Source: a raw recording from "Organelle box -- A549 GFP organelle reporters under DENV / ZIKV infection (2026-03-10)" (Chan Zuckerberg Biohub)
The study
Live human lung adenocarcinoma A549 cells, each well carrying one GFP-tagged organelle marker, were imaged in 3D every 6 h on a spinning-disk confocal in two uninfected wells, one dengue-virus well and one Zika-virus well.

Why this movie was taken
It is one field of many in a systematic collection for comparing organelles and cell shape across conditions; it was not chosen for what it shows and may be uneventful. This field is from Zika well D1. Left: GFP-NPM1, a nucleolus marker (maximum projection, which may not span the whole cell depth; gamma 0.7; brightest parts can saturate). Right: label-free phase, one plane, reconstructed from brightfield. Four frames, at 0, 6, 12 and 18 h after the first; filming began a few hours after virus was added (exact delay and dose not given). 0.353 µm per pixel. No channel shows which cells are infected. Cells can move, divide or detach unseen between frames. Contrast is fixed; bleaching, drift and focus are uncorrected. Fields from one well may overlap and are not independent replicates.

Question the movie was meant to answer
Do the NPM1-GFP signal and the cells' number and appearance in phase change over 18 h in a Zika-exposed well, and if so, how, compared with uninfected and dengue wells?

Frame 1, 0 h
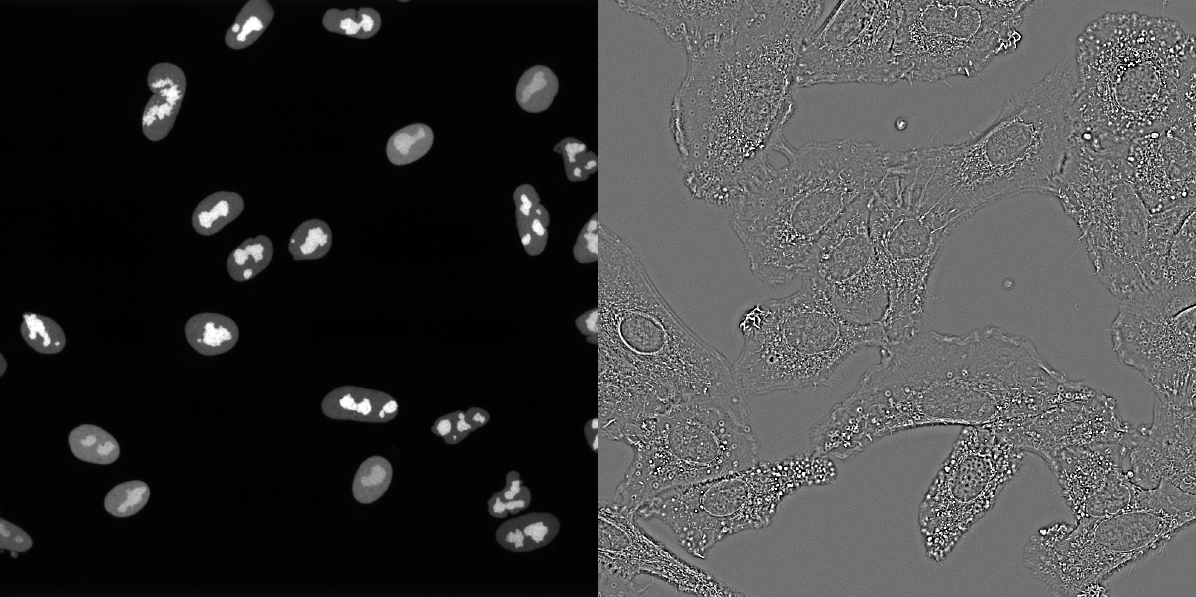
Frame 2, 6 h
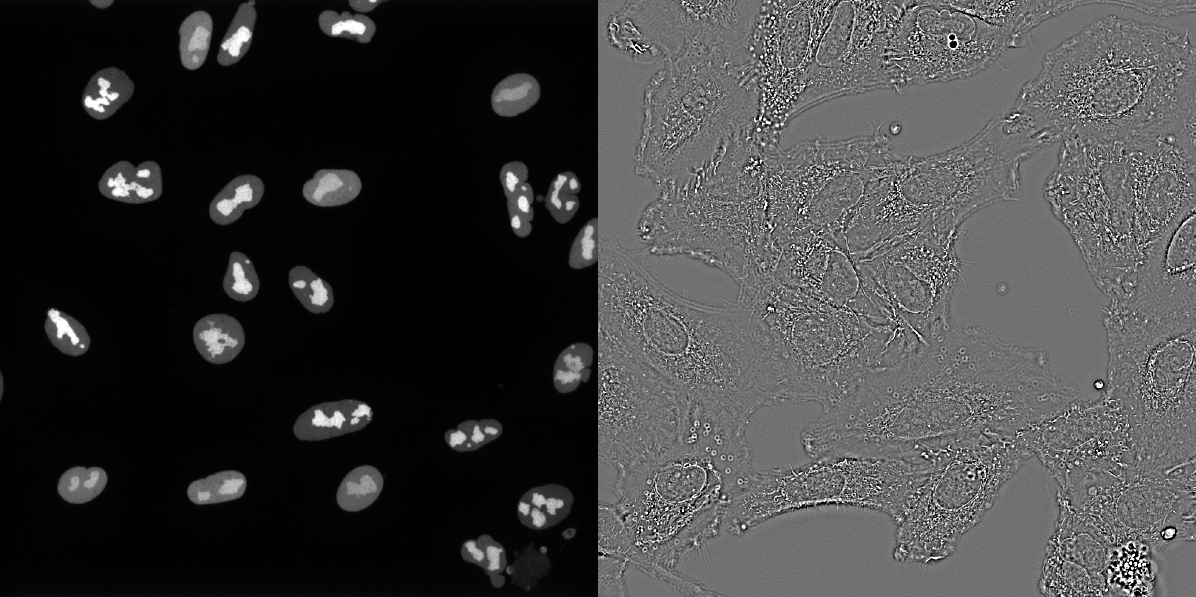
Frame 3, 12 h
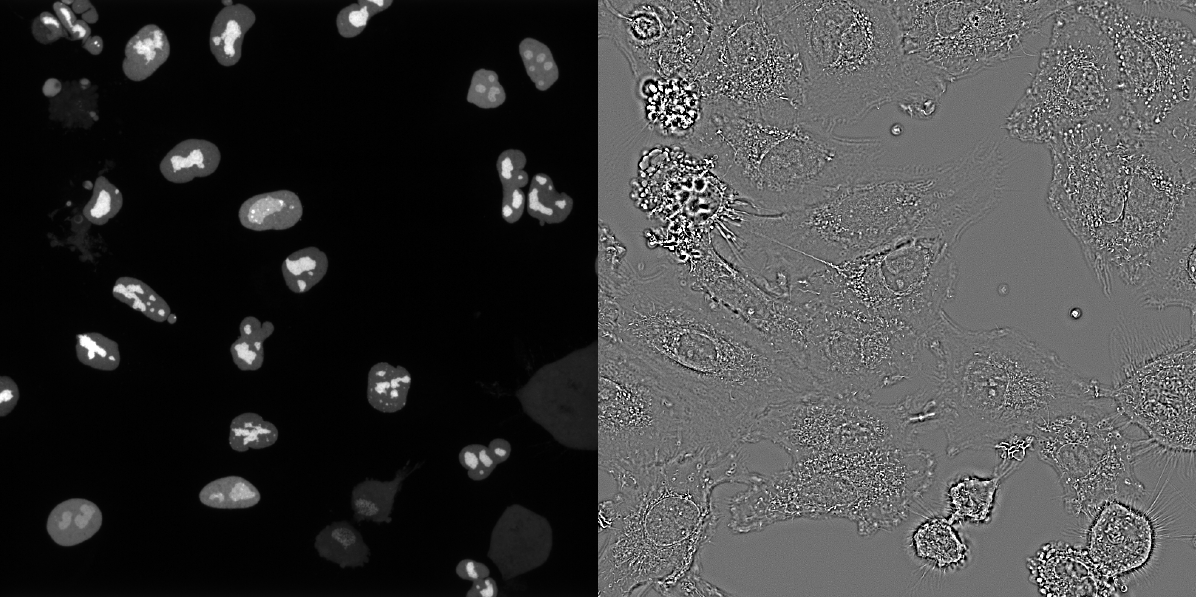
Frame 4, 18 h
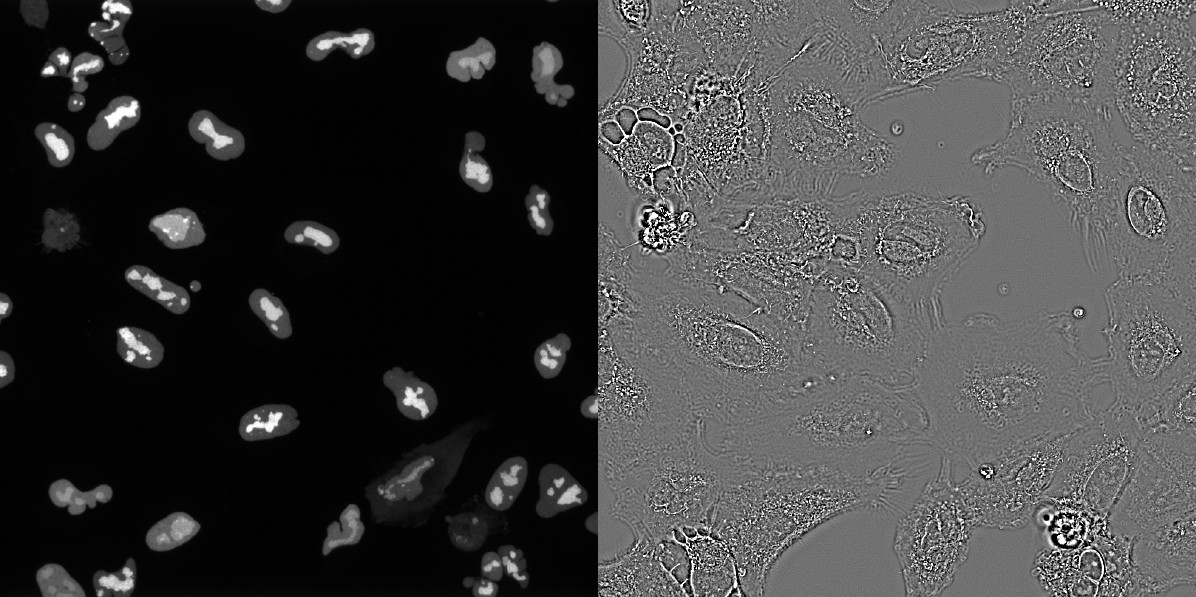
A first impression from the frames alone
Deeply lobed, budded and fragmented nuclei accumulate. Nuclei are mostly smooth or gently bent at 0 h, but many are deeply indented, budded or in linked lobes by 18 h, including in cells that are spread and have condensed nucleoli. The notes' counts put this above the uninfected fields. Viral ER compartments indenting nuclei, missegregation and lamina weakening could each do this. Few fields and one well per virus limit the inference.

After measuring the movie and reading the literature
More lobed nuclei late in one Zika-exposed well
In two fields of one Zika-exposed well, 14 of 34 lung-cancer cell nuclei were clearly notched or lobed 18 hours into filming, against 9 of 52 in three uninfected fields; whether the virus caused this, and how, was not tested.

What cannot be tested comes first: nothing in this record marks infected cells, viral membranes, lamina or DNA, and there is one Zika well. Cause and mechanism are therefore inference.

What is seen is solid in this field. Most nuclei start as smooth ovals, with a few exceptions; by 18 h many are notched, dumbbell-shaped, beaded or budded. Median solidity falls from 0.97 to 0.93 and strongly lobed nuclei rise from 1/17 to 10/24, under two thresholds. True fragmentation is confined to a few cells.

Across fields at 18 h, 14/34 nuclei are lobed in two Zika fields and 9/52 in three uninfected fields (p=0.024, nuclei treated as independent). Several results soften this. Uninfected fields also rise, from 2/73 at 0+6 h to 11/93 at 12+18 h. Zika is nominally higher at the start (5/50 vs 2/73). The main field was chosen for its look, leaving ZIKV10 (6/21 at 12+18 h) as the only independent Zika field. Dengue, at 5/31, is not distinguishable from uninfected.

The maximum projection could merge stacked lobes or clip depth, but all fields share it, and brightness and spacing are similar. Tilt or clipping was not testable.

Division is part of the story. Lobed nuclei appear where mitotic cells stood, in Zika and in uninfected fields. Removing nuclei with residual cytoplasmic NPM1, a rough and unvalidated sign of recent mitosis, leaves 14/48 Zika against 5/82 uninfected at 12+18 h; looser and stricter cuts agree, but 12 h alone does not reach significance at the two stricter cuts. Single lineages point to lasting lobing in Zika, but they are one pair per field and identities are inferred.

Phase offers a hint, no more. In 2 of 11 hand-picked 18 h nuclei the NPM1 body is a crescent beside a grainy mass that completes the oval. A texture test gave 1.32 in Zika, 1.11 in uninfected and 1.33 in dengue, and its size limit excluded those two nuclei, so it neither confirms nor refutes the idea. Perinuclear Zika compartments of 50-300 µm2 are known (PMC10754076), and vesicles cluster on one side of A549 nuclei (PMC13288479), so pressure from such a compartment is plausible: about 35%. Mitotic error, also reported (PMC5303270), is 30%; normal variation and a well or selection effect take 15% each.

What is left as new is a modest count over time, not a mechanism: a new case of a known kind. The deciding test is viral antigen, ER and lamin staining in replicate wells, scoring shape by infection and time since mitosis.

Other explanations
1. Faulty mitosis or post-mitotic nuclear reassembly, about 30%. For: mitotic cells at lower right at 12 h, then a lobed dim nucleus there at 18 h; one ZIKV10 daughter pair lobed at 6, 12 and 18 h (0.88/0.93, 0.93/0.91, 0.88/0.89), whereas one uninfected pair was near-smooth after division; small nuclear pieces. Against: one pair on each side; another uninfected pair was lobed after mitosis (un2_0, 0.90/0.89 at 18 h); some nuclei seem to deform in interphase. NPM1 cannot show spindles or lagging chromosomes.

2. Ordinary A549 early-G1 variation, about 15%. For: uninfected lobed nuclei exist and rise with time; lobed nuclei are smaller in both groups. Test: residual cytoplasmic GFP as a rough, unvalidated early-G1 sign. At 12+18 h the excess stayed under every cut: ring<12, 18/54 vs 7/89 (p=0.0002); <10, 14/48 vs 5/82 (p=0.0006); <9, 10/41 vs 5/77 (p=0.008). At 12 h alone it was not significant for <10 (3/22 vs 1/38) or <9 (3/21 vs 1/34).

3. Well, field-selection or stress difference not due to virus, about 15%. For: one Zika well, main field selected for the look, dead cells nearby, slightly more lobing already at 0+6 h. Against: ZIKV10 points the same way. Needs a replicate Zika well; cannot be run here.

4. Lamina weakening or other, about 5%: untestable here.

5. Touching nuclei: real in a few objects; the excess persisted after removing them.

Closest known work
Nearest opened: PMC10754076 (passages read), live imaging of ZIKV ER clusters merging into perinuclear compartments of 50-300 µm2. Same proposed structure; the passages returned do not measure nuclear shape. Left as new: only a count of lobed nuclei over time in a Zika-exposed well, without proof of infection.
PMC5915449 (passages read): ZIKV perinuclear factories from 12 h, DENV-2 more evenly spread, nuclear fragmentation at about 72 h; fixed Vero cells. 
PMC13517270 (passages read): ZIKV compartment beside the nucleus, toroidal shape strain-dependent. 
PMC13288479 (abstract and keyword passages): replication vesicles cluster on one side of the nucleus in A549. 
PMC8699624 (opened; no nuclear-shape match): toroidal viroplasm. 
PMC10766649 (passages read): SUN2 and replication organelles, A549 included; no nuclear-shape passage. 
PMC5303270 (passages read): extra centriolar foci in ZIKV- and DENV-infected HeLa, multipolar spindles with ZIKV; supports the mitotic rival. 
PMC5180086, PMC9093132 (abstract openings only): ZIKV mitotic abnormalities in neural progenitors. 
PMC9640912 (passages read): live DENV ER reporter, different readout.

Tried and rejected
A plain threshold merged touching nuclei and picked mitotic chromosomes; replaced, with touching pairs flagged. One script crashed. Size alone cannot explain the excess fully, but lobed nuclei are smaller in both groups. The early-G1 filter did not remove the excess at 12+18 h; under the strictest cut main alone was only 5/26. The phase-texture test did not separate Zika from dengue and missed the two clearest crescents. My earlier wording that dengue lies between, and that uninfected fields change little, was too strong and is withdrawn.

